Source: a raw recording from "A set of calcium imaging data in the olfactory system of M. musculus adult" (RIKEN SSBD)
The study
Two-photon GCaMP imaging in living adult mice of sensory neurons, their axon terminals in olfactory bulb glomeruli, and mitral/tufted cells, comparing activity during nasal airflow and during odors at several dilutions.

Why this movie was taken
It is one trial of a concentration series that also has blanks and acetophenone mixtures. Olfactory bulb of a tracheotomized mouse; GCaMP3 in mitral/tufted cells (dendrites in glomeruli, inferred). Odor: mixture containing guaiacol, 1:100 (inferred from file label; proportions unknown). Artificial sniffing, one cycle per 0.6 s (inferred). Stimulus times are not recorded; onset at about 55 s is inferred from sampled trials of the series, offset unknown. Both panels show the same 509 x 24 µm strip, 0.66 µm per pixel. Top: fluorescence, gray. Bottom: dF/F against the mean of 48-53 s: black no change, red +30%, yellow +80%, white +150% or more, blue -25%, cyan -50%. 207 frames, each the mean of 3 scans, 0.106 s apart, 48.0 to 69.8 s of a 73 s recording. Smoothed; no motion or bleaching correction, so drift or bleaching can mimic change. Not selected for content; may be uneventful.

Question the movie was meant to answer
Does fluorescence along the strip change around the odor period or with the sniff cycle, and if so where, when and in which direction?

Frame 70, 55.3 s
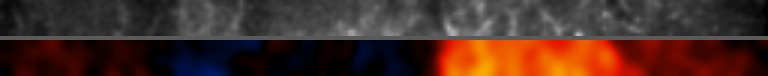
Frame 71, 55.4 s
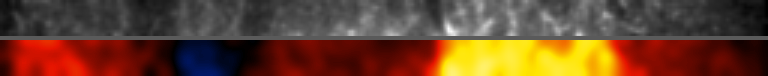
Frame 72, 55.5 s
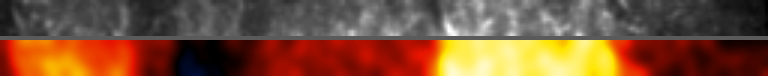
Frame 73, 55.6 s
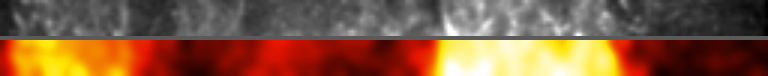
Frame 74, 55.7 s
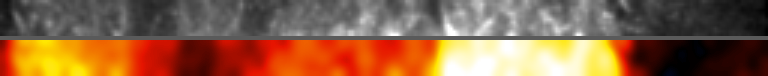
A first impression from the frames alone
The strongest, fastest responder shuts off during the odor, then loses its airflow rhythm for at least 10 s. Frames: calcium rises from near its mean at 55.2 s to about 130% by 55.7-55.8 s, falls from 56.4 s, reaches its mean near 59 s, and stays 4-13% below it to the end with no detectable 0.6 s rhythm. Glomeruli on both sides keep cycling, and the flank and tufts stay odor-driven until about 61.5 s. Established: GCaMP3 clears within tenths of a second at body temperature, so the 2 s fall is not just indicator decay, and strongly driven sensory neurons can adapt or enter depolarization block. Inference: the very strength of the first input may silence this channel, including its airflow response. The glomerulus would then signal odor onset rather than odor presence. Lasting presynaptic or lateral inhibition is an equal alternative.

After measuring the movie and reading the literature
Strongest odor channel shuts off, loses airflow rhythm
In one mouse, the spot in the smell centre that answered an odor first fell back to its resting level in all four odor trials while the odor was still driving its neighbors, and after the strongest dose it also stopped following the nasal airflow for about ten seconds.

The cause could not be tested: only mitral/tufted dendrites were imaged, in one mouse and one field, one trial per condition, with no drug or odor record.

What is seen is clear. Before odor, this zone follows the artificial sniff every 0.6 s. It fires first and highest near 55 s, is half gone at 57.1 s and crosses baseline at 59.6 s, when the far left is still at twice its resting level. It settles 27% below its mean, under any pre-odor trough. Its rhythm stays under a quarter of normal from 57.9 s to at least 68.8 s, with a faint return at the very end. The adjacent right zone keeps cycling, so airflow continued and the measure finds a rhythm where one exists. Shift is 0.4 um or less.

The fall during odor repeats in 4 of 4 odor trials and is absent in 1 of 1 blank. Rhythm loss before odor end occurs in 3 of 4; at 1:8100 it comes just after. The long loss occurs in 1 of 4. For guaiacol the loss lasts 10.9, 2.4 and 1.5 s from strong to weak, but the two lower doses differ little. The rhythm returns near its old phase in the two trials compared.

Across 16 zone-trials, higher peaks go with less rhythm after odor (-0.77, and -0.65 without this zone; not independent). Several measurements go against a plain strength rule: fall time does not change with dose; tuft B keeps more rhythm at 1:100 than at 1:900; acetophenone mixture silences longer than guaiacol at the same dilution; the zone rebounds at 1:900; and rhythm sags again without odor at 1:8100.

I favor adaptation or spike block in the sensory neurons at about 0.5, with bulb inhibition at 0.35. The indicator floor was tested: at 1:8100 two thirds of the rhythm is visible at -21%, while at 1:100 it is nearly gone at -5%. Averaging and smoothing cannot produce a loss confined to one zone, but the excerpt hides the end of the recovery.

The nearest paper opened, PMC8059884, shows stronger adaptation and weaker sniff coupling of glutamate input at higher concentration. What may be new is loss of the clean-air rhythm beyond the odor. The probable source paper and Lecoq 2009 were not readable, so novelty is provisional. The decisive test is imaging sensory terminals of this glomerulus through odor and recovery, with repeats.

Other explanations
1. Presynaptic, intraglomerular or lateral inhibition. For: fall overlaps the rise of tuft B; level goes below pre-odor troughs; rebound at 1:900; later re-decline; bulb-side adaptation is published (PMC8474650). Against: right and tuft A keep rhythm, so it must be zone-specific; at 1:100 silence outlasts the other zones' odor responses by about 8 s. About 0.35, possibly jointly with adaptation.
2. Indicator floor hiding a remaining rhythm. Tested: at 1:8100 the zone shows 0.67 of its rhythm at F -21% (63.5 s), while at 1:100 it shows 0.07 at F -5% (60 s). A low level alone therefore does not hide it; a floor may deepen the loss at -27 to -30%. About 0.05 as main cause.
3. Slow state or excitability change unrelated to odor. For: late re-declines at 1:8100 and in tuft B at 1:100. Against: blank rhythm never drops under 0.97 in this zone; fall is odor-timed in 4 of 4. About 0.05 for the fall, higher for the extra length at 1:100.
4. Focus, drift, bleaching. Against: shift 0.4 um or less; adjacent zone unaffected; fine structure returns at 1:900 (correlation 0.89, 0.65, 0.87). Under 0.02.
5. Slow indicator decay. Against: fall starts while neighbors stay driven. The tau comparison is weak at 1:100 (1.1 s against off-taus 0.95-1.4 s). Under 0.02.
6. Airflow stopped. Against: right zone and tuft A continue. Under 0.01.
7. Depolarization block of the mitral/tufted cells themselves. Against: F is below baseline. About 0.02.

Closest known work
- PMC8059884 (opened), the nearest paper opened: glutamate onto mitral/tufted dendrites, 2 Hz inhalation, three concentrations. Same: higher concentration gives highly adapting responses and lower sniff coherence (0.86 to 0.56), with strongly responsive glomeruli adapting more. Left as new: loss of the clean-air rhythm outlasting the odor, and its return near the old phase; not described in the passages I read.
- Lecoq et al. 2009, PMC6666444 (tried, not available): 'Peripheral adaptation codes for high odor concentration in glomeruli'. PMC4585128 cites it as fast peripheral adaptation at high concentration. May be closer; unread.
- PMC4585128 (opened): 30 s odor reduces later glomerular odor responses for minutes; nerve stimulation stays normal, so peripheral. Differs: odor pulses, not airflow rhythm.
- PMC8474650 (opened): repeated odor reduces output while input stays fairly stable; supports rival 1.
- PMC11908152 (opened): non-monotonic responses, stated not to be rapid adaptation.
- Iwata et al. 2017: probable source, not opened.

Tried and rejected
Rejected by test: drift and focus (block registration), saturation, duplicate frames, airflow loss, and indicator floor as full cause. Bleaching is rejected by recovery in other trials. Processing: averaging 3 scans to 0.106 s cannot remove a 0.6 s rhythm, and the same processing keeps it in the adjacent zone and the blank; smoothing is a few micrometers against a 110 um zone; fixed contrast and gamma change percentages, not timing (my dF/F sizes depend on undoing gamma with an unknown offset). The 48-69.8 s excerpt truncates recovery at 1:100, so its full duration is unknown. A 2.7 Hz peak, perhaps the animal's own breathing, is separate from the 1.67 Hz rhythm. Not established: strict dose law, or 'stronger peak means longer silence' (tuft B contradicts it). Exponential fits at bounds not used.

